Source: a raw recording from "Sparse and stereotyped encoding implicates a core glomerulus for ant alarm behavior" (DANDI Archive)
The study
The authors image odour-evoked calcium signals in the antennal lobe, the brain's first smell centre, of living clonal raider ants (Ooceraea biroi). They ask how alarm pheromones are represented across glomeruli and how alike this is between individuals. Ants received alarm pheromones, general odorants or paraffin oil (negative control).

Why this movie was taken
It is one recording of many, from the general odorant experiment: 48% 3-hexanone, given from 2.3 to 7.3 s to a 60-day-old female worker. Transgenic olfactory sensory neurons express GCaMP6s (ObirOrco-QF2, 15xQUAS-GCaMP6s), which brightens as calcium rises; their axons end in the glomeruli. Right antennal lobe; up is lateral, right is anterior, though the picture may be rotated or mirrored. Left panel: fluorescence, dim planes brightened. Right panel: rise over the first two volumes, black 0% or less to white +442%; falls are not shown, and movement or depth drift can cause speckle, patches or bright edges. Maximum projection of 8 of 33 planes (35-140 µm deep, 15 µm apart), so depth is lost. Sideways movement was corrected per plane; bleaching was not. 40 volumes, about 1.2 s apart, 0 to 47.18 s; 0.385 µm per pixel.

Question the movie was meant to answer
Does fluorescence in the antennal lobe change around the 3-hexanone stimulus, and if so where, when and for how long?

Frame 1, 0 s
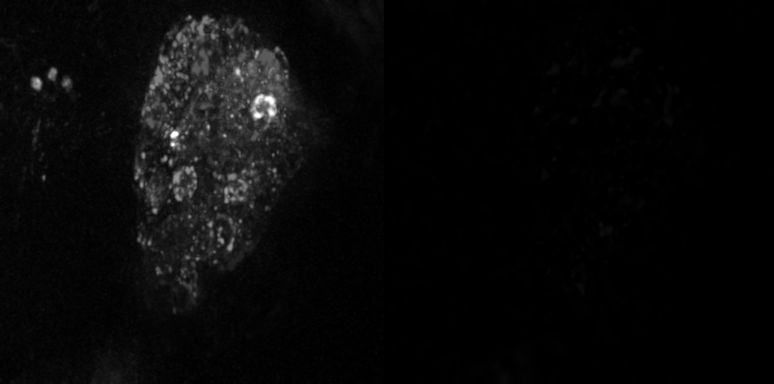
The lobe is at rest, about two seconds before the odour arrives. Olfactory sensory neurons in the antenna send axons here, and in insects generally, neurons sharing a receptor converge on the same glomerulus, where they synapse onto projection neurons and local interneurons. Clonal raider ants have about 500 glomeruli, reflecting their greatly expanded odorant receptor family. An odorant that opens receptor-Orco channels depolarises these neurons; spikes reach the terminals, calcium enters, and GCaMP6s brightens. The signal therefore reports sensory input, not the output of the lobe.

The resting sensor already outlines the lobe as a dense field of axon terminals. Several glomeruli appear as rings of bright puncta around a darker core, probably because the sensory terminals crowd the rim while unlabelled dendrites fill the centre. One anterior ring is much brighter than the rest, but resting brightness mixes sensor amount, terminal density, resting calcium and the display scaling, so it need not mean activity. The few bright spots outside the lobe are of uncertain identity.

The rise map is almost black, as it must be while this volume forms part of its own baseline. The test is whether 3-hexanone, a ketone used as a general odorant, recruits a few glomeruli, many or none, and for how long.

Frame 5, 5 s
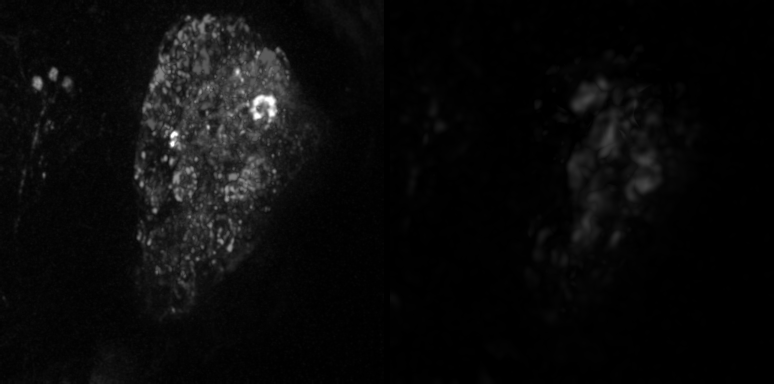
Calcium is now rising in olfactory sensory terminals in several glomeruli, midway through the odour pulse. The rise map stays near baseline speckle through 4 s, then by 5 s shows smooth, glomerulus-sized patches in the central and anterior lobe and one separate lateral patch, each up to roughly twice its resting fluorescence, while the outermost lateral margin and the posterolateral lobe change little. The probable cause is 3-hexanone opening several receptor types, so that their neurons fire together. The visible onset comes between about 1.3 and 2.5 s after the nominal start of the pulse; odour delivery, the slow rise of GCaMP6s and the 1.2 s volume interval probably all contribute.

The brightest resting ring shows little rise so far, supporting the caution that resting brightness does not predict response. The patches are still well below the top of the scale and overlap in projection, so glomeruli cannot be counted.

Some of the change is probably movement: structures at the medial tip alter their outline, and a beaded process outside the lobe has become clearer. A depth shift alone would less readily give such broad, abrupt patches, but only their later decay can test this.

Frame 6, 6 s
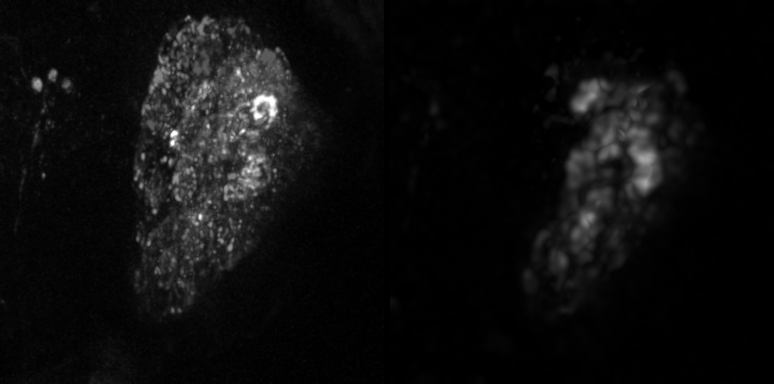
Sensory input is climbing steeply while the odour is still on. Within one volume, the patches that appeared at 5 s brighten in place, the strongest by two- to threefold: the lateral patch holds its position, and the separate anterior patches become a nearly continuous curved band. This persistence favours terminals still loading with calcium over a passing movement artefact. Continued firing and the slow rise of GCaMP6s probably both contribute.

More glomeruli have also crossed the visible threshold, as many small, dark-bordered patches now run through the central lobe to its medial end. They may receive neurons less sensitive to 3-hexanone, recruited as odour builds up at the antenna, or they may have started together with a weaker signal. The resting puncta in the medial lobe are still recognisable but harder to see because signal fills in around them, so most of that change is probably the response itself. Only at the medial tip do outlines shift, suggesting slight depth drift there.

The response is broad but selective: the posterolateral lobe, where the resting puncta keep their pattern, and a central gap stay dark, so the sensory neurons have not all been driven alike.

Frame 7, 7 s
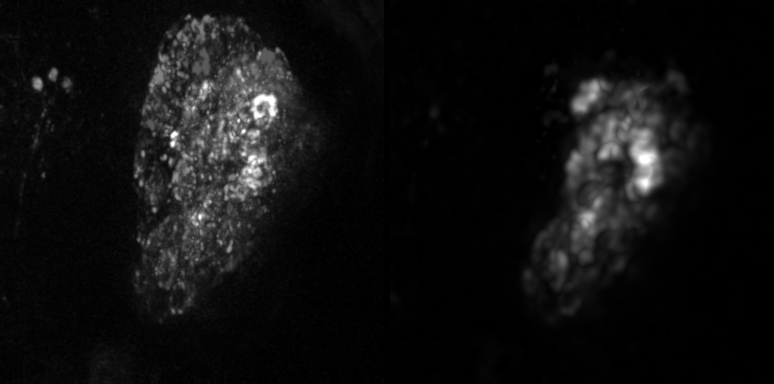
Calcium is still rising in the sensory terminals as the odour pulse ends, and almost every responding glomerulus gains. Terminals in the anterior band remain furthest ahead, with two spots just reaching the top of the rise scale at about fourfold above rest, and the glomeruli beneath them brighten in the fluorescence too. The central patch beside the dark gap grows in much the same proportion as the band, by about half or more, the medial patches by up to about half, and the lateral patch by about a quarter. So the pattern is mainly scaling up: the anterior neurons probably have receptors more sensitive to 3-hexanone, while the lateral patch's smaller step could reflect weaker drive, adaptation or presynaptic inhibition from local neurons; this movie cannot separate these.

The outline of the active area hardly spreads, so this step mainly strengthens glomeruli already recruited, including weak ones that now stand out. The central gap and posterolateral lobe remain dark.

Some depth drift continues: a ring comes into view at the medial tip, and a patch medial to the gap changes into curved outlines. Small changes there are therefore unreliable, but drift does not readily explain the steady growth in place elsewhere.

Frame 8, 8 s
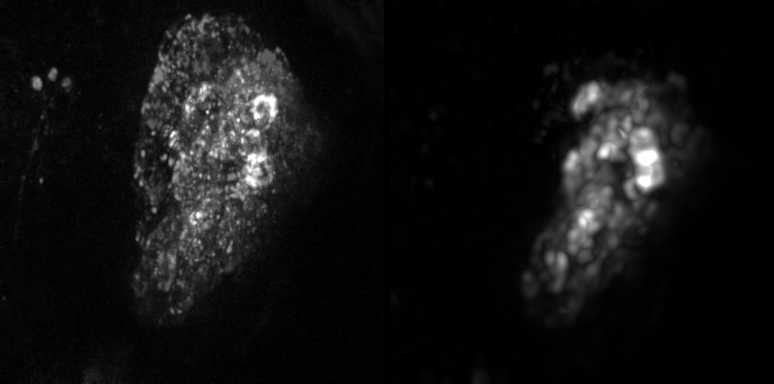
Calcium in the sensory terminals keeps climbing about a second after the odour pulse nominally ended. The anterior band's two spots at the top of the rise scale have broadened, so further growth there would be hidden. In the fluorescence, the glomerulus beneath the band now stands out as a bright ring, supporting terminals crowded around its rim. The overshoot probably reflects odour lingering at the antenna and the slow kinetics of GCaMP6s, so it need not mean that firing is still increasing.

Weaker glomeruli also gain: the central patch, those along the posterior edge of the active zone and several medial ones brighten in place, many by a third or more within one volume. The central gap narrows as its medial side fills with a faint signal. Part of this surge is probably movement, because fine structure in the medial lobe and the beaded process outside the lobe shift in the same volume, even though the ring at the medial tip stays in view. The posterolateral lobe stays dark, so selectivity persists.

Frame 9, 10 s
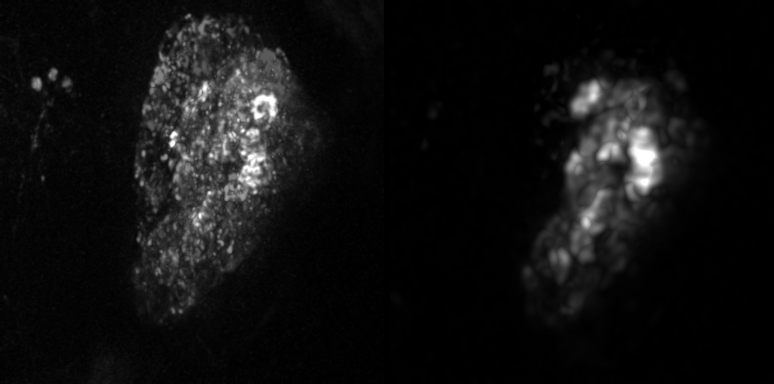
Sensory input to the glomeruli is now splitting in time: about two seconds after the pulse, terminals in the anterior band hold their calcium while many weaker glomeruli drop back. The band's two saturated spots stay separate, with a slightly dimmer zone between them, so they may be two glomeruli. The small patches between the band and the medial lobe, those along the posterior edge and several toward the medial end have lost about a fifth or more of their rise since 8 s, returning to near their 7 s level or slightly above. The lateral patch stays about as bright, and the central patch loses a little.

The anterior neurons probably have receptors that respond to the low odour concentration left at the antenna, so they fire longer; slow calcium clearance after a larger load could look the same. Weaker inputs would drop out first, perhaps helped by presynaptic inhibition.

Some of this is drift: the ring at the medial tip blurs, the bright ring beneath the band breaks into patches, and a new streak crosses the medial lobe. Part of the medial fall may simply undo the brief surge at 8 s, so it needs confirmation from later volumes. The posterolateral lobe remains unrecruited.

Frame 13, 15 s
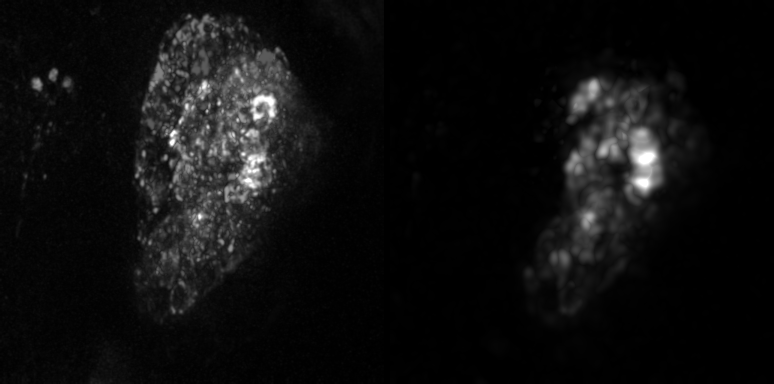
Sensory terminals are now clearing calcium across most of the responding lobe, but slowly: about seven seconds after the pulse, the response remains well above baseline. The lateral and central patches gradually dim in place, and many medial glomeruli fade too over several volumes, which supports the earlier suggestion of a medial decline. The ring that has reappeared at the medial tip in the fluorescence, with thin outlines in the rise map, is more likely drift than new input.

Terminals in the anterior band remain most loaded. Its two spots are still at the top of the scale, so any early fall in them is hidden, but the zone between them and the band's lateral end have begun to dim. The band briefly dimmed and recovered near 12 s, with the fluorescence beneath it, probably through movement rather than a second burst of input.

Such a long tail probably reflects lingering odour and continued firing, added to slow calcium clearance and GCaMP6s decay. In flies, sensory neurons can keep firing for seconds after an intense odour pulse (PMC4994068). The posterolateral lobe and central gap remain dark, so the spatial pattern outlasts the pulse.

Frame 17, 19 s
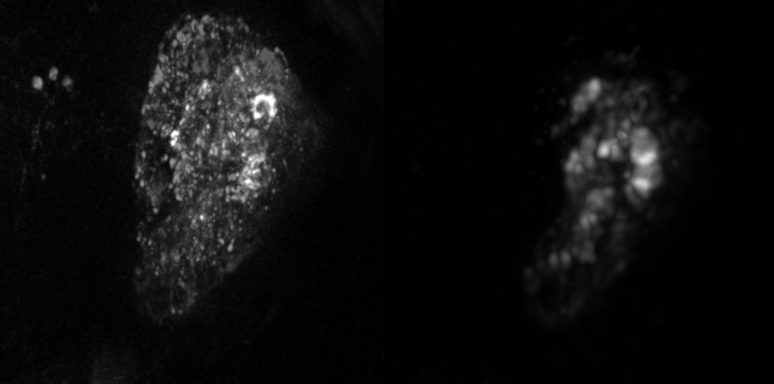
Calcium is now falling clearly in the most strongly driven terminals. The anterior band's two spots have dropped below the top of the rise scale, losing about a quarter of their rise, though they remain the brightest part of the response. The fall is gradual over about 4 s, and the glomerulus beneath the band dims in the fluorescence too. A larger load loses more calcium per second even at the same fractional rate, so this need not mean that these neurons stopped firing sooner.

The lateral patch loses a similar share, about a fifth to a quarter, so its terminals are clearing at much the same fractional rate. The central patch beside the gap swings up and down between volumes and happens to be bright now, so it gives no reliable sign of longer firing. The patch medial to the gap also alternates between a rounded shape and a curved outline from one volume to the next, which favours small back-and-forth movements over new input.

The response is still widespread about 12 s after the pulse, longer than GCaMP6s decay alone would usually explain, so lingering odour or continued firing probably sustains it.

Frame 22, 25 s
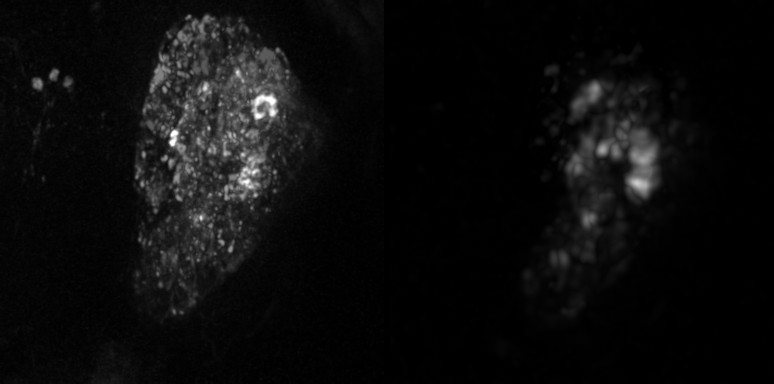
Sensory terminals continue to clear calcium, now at different rates even within the anterior band. Its two spots were almost equally bright at 19 s, but the lateral one has since dimmed by about a third while the medial one has lost much less and now leads the response. The band therefore probably contains at least two glomeruli whose receptor neurons differ in how long they keep firing, or whose terminals differ in calcium clearance; a small depth shift could exaggerate the difference.

The lateral patch fades slowly, and the posterior group and the central patch beside the gap weaken somewhat more, by roughly a fifth to a third. Medial glomeruli are mostly fainter, although one small patch stands out as its neighbours dim. The larger patch just medial to the gap still flickers between volumes, so its exact timing is unreliable.

Faint specks along the posterolateral margin come and go, which favours movement over late recruitment. Almost 18 s after the pulse, the same spatial pattern survives at lower strength.

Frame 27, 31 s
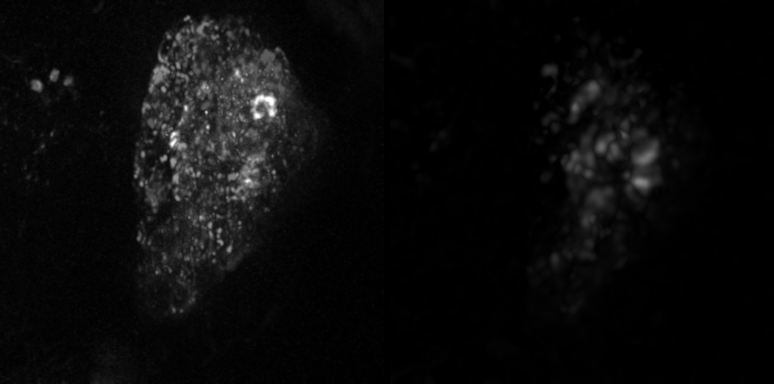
Calcium continues to drain from the responding sensory terminals, and the lateral patch, the central patch and the anterior band's lateral spot all lose roughly a third of their rise since 25 s. The small medial patch that stood out loses about half, so medial input is still the quicker to fade. Much of the lobe is therefore clearing at a similar fractional rate, as expected if shared causes such as lingering odour or sensor decay set the tail.

The band's medial spot is harder to read. It drops by about a third at 28 s, returns to nearly its 25 s level at 29 s, then drops again, ending close to the lateral spot at 31 s. A rebound that large within 1.2 s, long after the pulse, is more likely movement than calcium, so this near-equality neither supports nor rules out a difference in firing duration or clearance.

A depth shift around 27 to 28 s fits this: hooked outlines along the posterolateral margin appear and persist, the resting puncta there change pattern, and the process outside the lobe breaks into dots. Late recruitment is the less likely reading. About 24 s after the pulse, terminals still remain above baseline.

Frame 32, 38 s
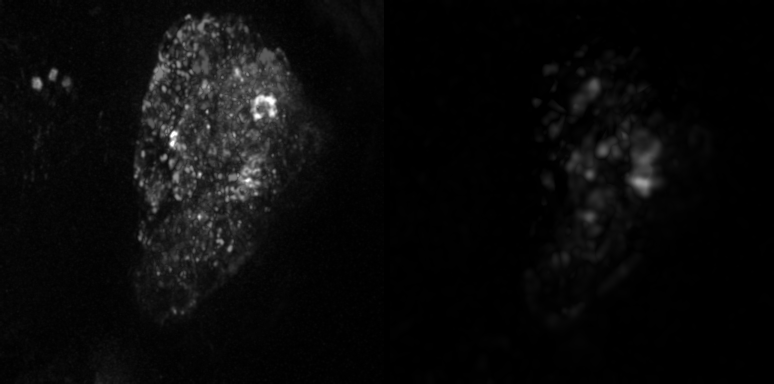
Sensory terminals are clearing calcium only slowly now, and about 30 s after the pulse the glomeruli that responded most strongly are still above baseline. The anterior band's lateral spot fades, while its medial spot is somewhat above its 31 s level and leads again. The near-equality at 31 s was therefore probably a brief dip, and the idea that the two spots differ in firing duration or calcium clearance regains some support, though depth drift could still contribute. The central patch beside the gap weakens a little, and the lateral patch fades slightly.

One small spot on the posterior side of the gap does the opposite: it strengthens over several volumes and is now almost as bright as during the pulse. Fresh input to a single spot so late is possible, but a bright punctum drifting into a sampled plane is more likely, because the same spot brightens in the fluorescence and the posterolateral outlines grow over the same period.

So slow a tail probably reflects residual odour or continued firing, but slow drift now adds to it, so its true size is uncertain. The small medial patch brightens and dims between volumes, and thin outlines appear around the medial tip and anteromedial edge, where the lobe's border has shifted; neither is convincing evidence of new input.

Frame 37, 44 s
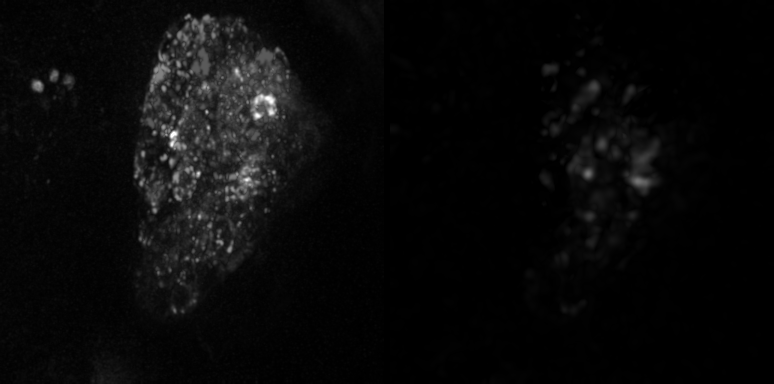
Calcium in the sensory terminals is approaching baseline but has not reached it, about 36 s after the pulse. The anterior band dims throughout, and its medial spot still leads. The central patch beside the gap and the lateral patch also fade, and the small medial patch is now faint. The small spot on the posterior side of the gap rose further, to about its pulse-time brightness at 41 s, and has slipped back only slightly. Because it climbed while its neighbours declined, drift of a bright punctum into a sampled plane is a better explanation than prolonged firing.

The brightest resting ring, which had risen modestly with the odour, is now somewhat dimmer than before the pulse. Bleaching or a depth change may therefore have removed roughly a tenth or more of the fluorescence, far too little to explain the several-fold fall in the anterior band, but enough to make the remaining calcium signal look smaller than it is.

Patches along the posterolateral margin brighten at 41 to 42 s and largely subside by 44 s. Their sharp, angular outlines and the simultaneous change in the resting puncta nearby favour a brief depth shift over late odour input. The remaining signal keeps the spatial pattern set during the pulse, probably through lingering odour or slow clearance, with drift adding an uncertain share.

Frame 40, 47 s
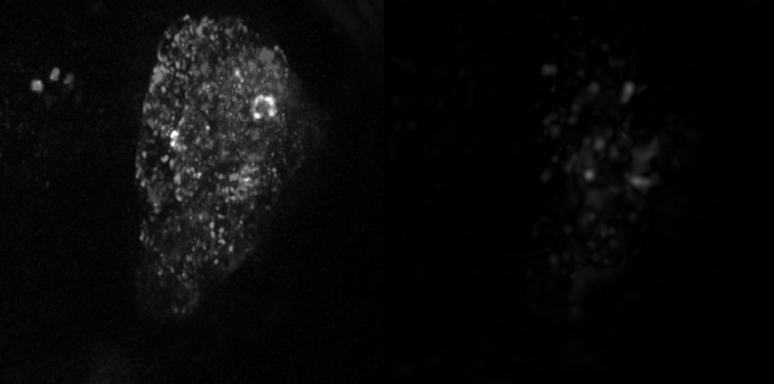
A few sensory terminals that responded strongly still appear to hold calcium above baseline at the end of the recording, 40 s after the pulse. The anterior band dips at 46 s and partly recovers, ending about a quarter to a half below its 44 s level, so some clearance probably continues, mixed with movement. The small spot beside the gap nearly holds.

A narrow patch near the brightest resting ring strengthens over these volumes, while posterolateral patches stay about the same. The ring at the medial tip loses its outline at the same time, so continuing depth drift is more likely than late recruitment.

Overall, 3-hexanone was followed by broad but selective sensory input: it appeared by 5 s, was strongest around 8 to 10 s, then decayed slowly largely in place. Lingering odour or slow clearance could explain the tail, but one trial cannot separate these from drift. Airflow alone is an unlikely cause, because an equal pulse of propionic acid in the same ant gave no comparable early rise, although a paraffin oil trial would be the better control.

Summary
In the ant's antenna, odours that open receptor-Orco channels depolarise olfactory sensory neurons. Their spikes carry calcium into terminals in the antennal lobe, where GCaMP6s reports sensory input rather than the lobe's output. At 0 s the lobe was at rest, with terminals outlining several glomeruli as rings. The 3-hexanone pulse ran from 2.3 to 7.3 s. Calcium visibly rose by 5 s in the central and anterior lobe and a lateral patch, then climbed through 8 s across many glomeruli, including medial ones, while the posterolateral lobe and a central gap stayed largely dark. An anterior band responded most and reached the top of the scale from about 7 to 16 s, so its exact peak is hidden. Weaker glomeruli fell back from a brief maximum at 8 s, which movement probably exaggerated, and the band had clearly fallen by 19 s. By 31 s the medial patches had dropped to about a fifth to a third of their peak and the rest to roughly a third to a half; a weak anterior and central remainder persisted to 47 s. Lingering odour, continued firing and slow calcium clearance could sustain this tail, with depth drift adding an uncertain share.

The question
Yes: fluorescence rises around the stimulus, mainly in the central and anterior lobe, with a lateral patch and weaker medial glomeruli. The 4 and 5 s volumes bracket its clear onset, 7 to 10 s show its strongest phase, and 15 to 31 s show decay largely in place. The movie answers where and when the main response occurs clearly, but duration only partly. Elevation lasting tens of seconds is convincing in the anterior band; the faint signal at 44 to 47 s covers an area no larger than depth shifts produce in another recording of this ant. Projection prevents counting glomeruli. Other recordings help with cause: propionic acid in the same ant gave no comparable early rise, which argues against airflow, while a second 3-hexanone recording again drove the anterior band and lateral patch by 5 to 8 s, though far more weakly and narrowly. The paraffin oil trial is still needed. In related work, 48% 3-hexanone often drove broad responses in young ants and much weaker ones at 60 days (PMC11265976), so so broad a response in a 60-day-old ant is notable.

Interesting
First, glomeruli differ in duration: several medial patches halve by about 18 to 23 s, the lateral and central ones at about 25 to 30 s. Their neurons may differ in sensitivity to residual odour, adaptation or presynaptic inhibition. I am moderately sure of the difference, since movement inflated the medial peak, but not of its cause. Repeated concentration series with a measured odour time course, then GABA receptor blockers, could test this.

Second, the brightest resting ring rises only modestly, by less than its own resting level, while the anterior band exceeds fourfold. Its terminals may hold more sensor or higher resting calcium, or their receptor may respond only weakly to 3-hexanone. I am fairly sure of the weak response, although signal from nearby planes could contribute to it. An odour panel, with a calcium-insensitive marker to normalise sensor amount, would help separate these.

Third, the anterior band's two spots stay separate throughout and are similarly bright at 19 s, but the medial one is ahead at 25, 38 and 44 s. They may be separate glomeruli with different receptors, or parts of one sampled differently as depth drifts. Confidence is moderate, because in the second 3-hexanone recording the medial spot was again stronger and far longer lasting than the lateral one, though that recording also drifts. Finely spaced, motion-corrected volumes over repeated trials, with glomerular borders stained afterwards, would decide.

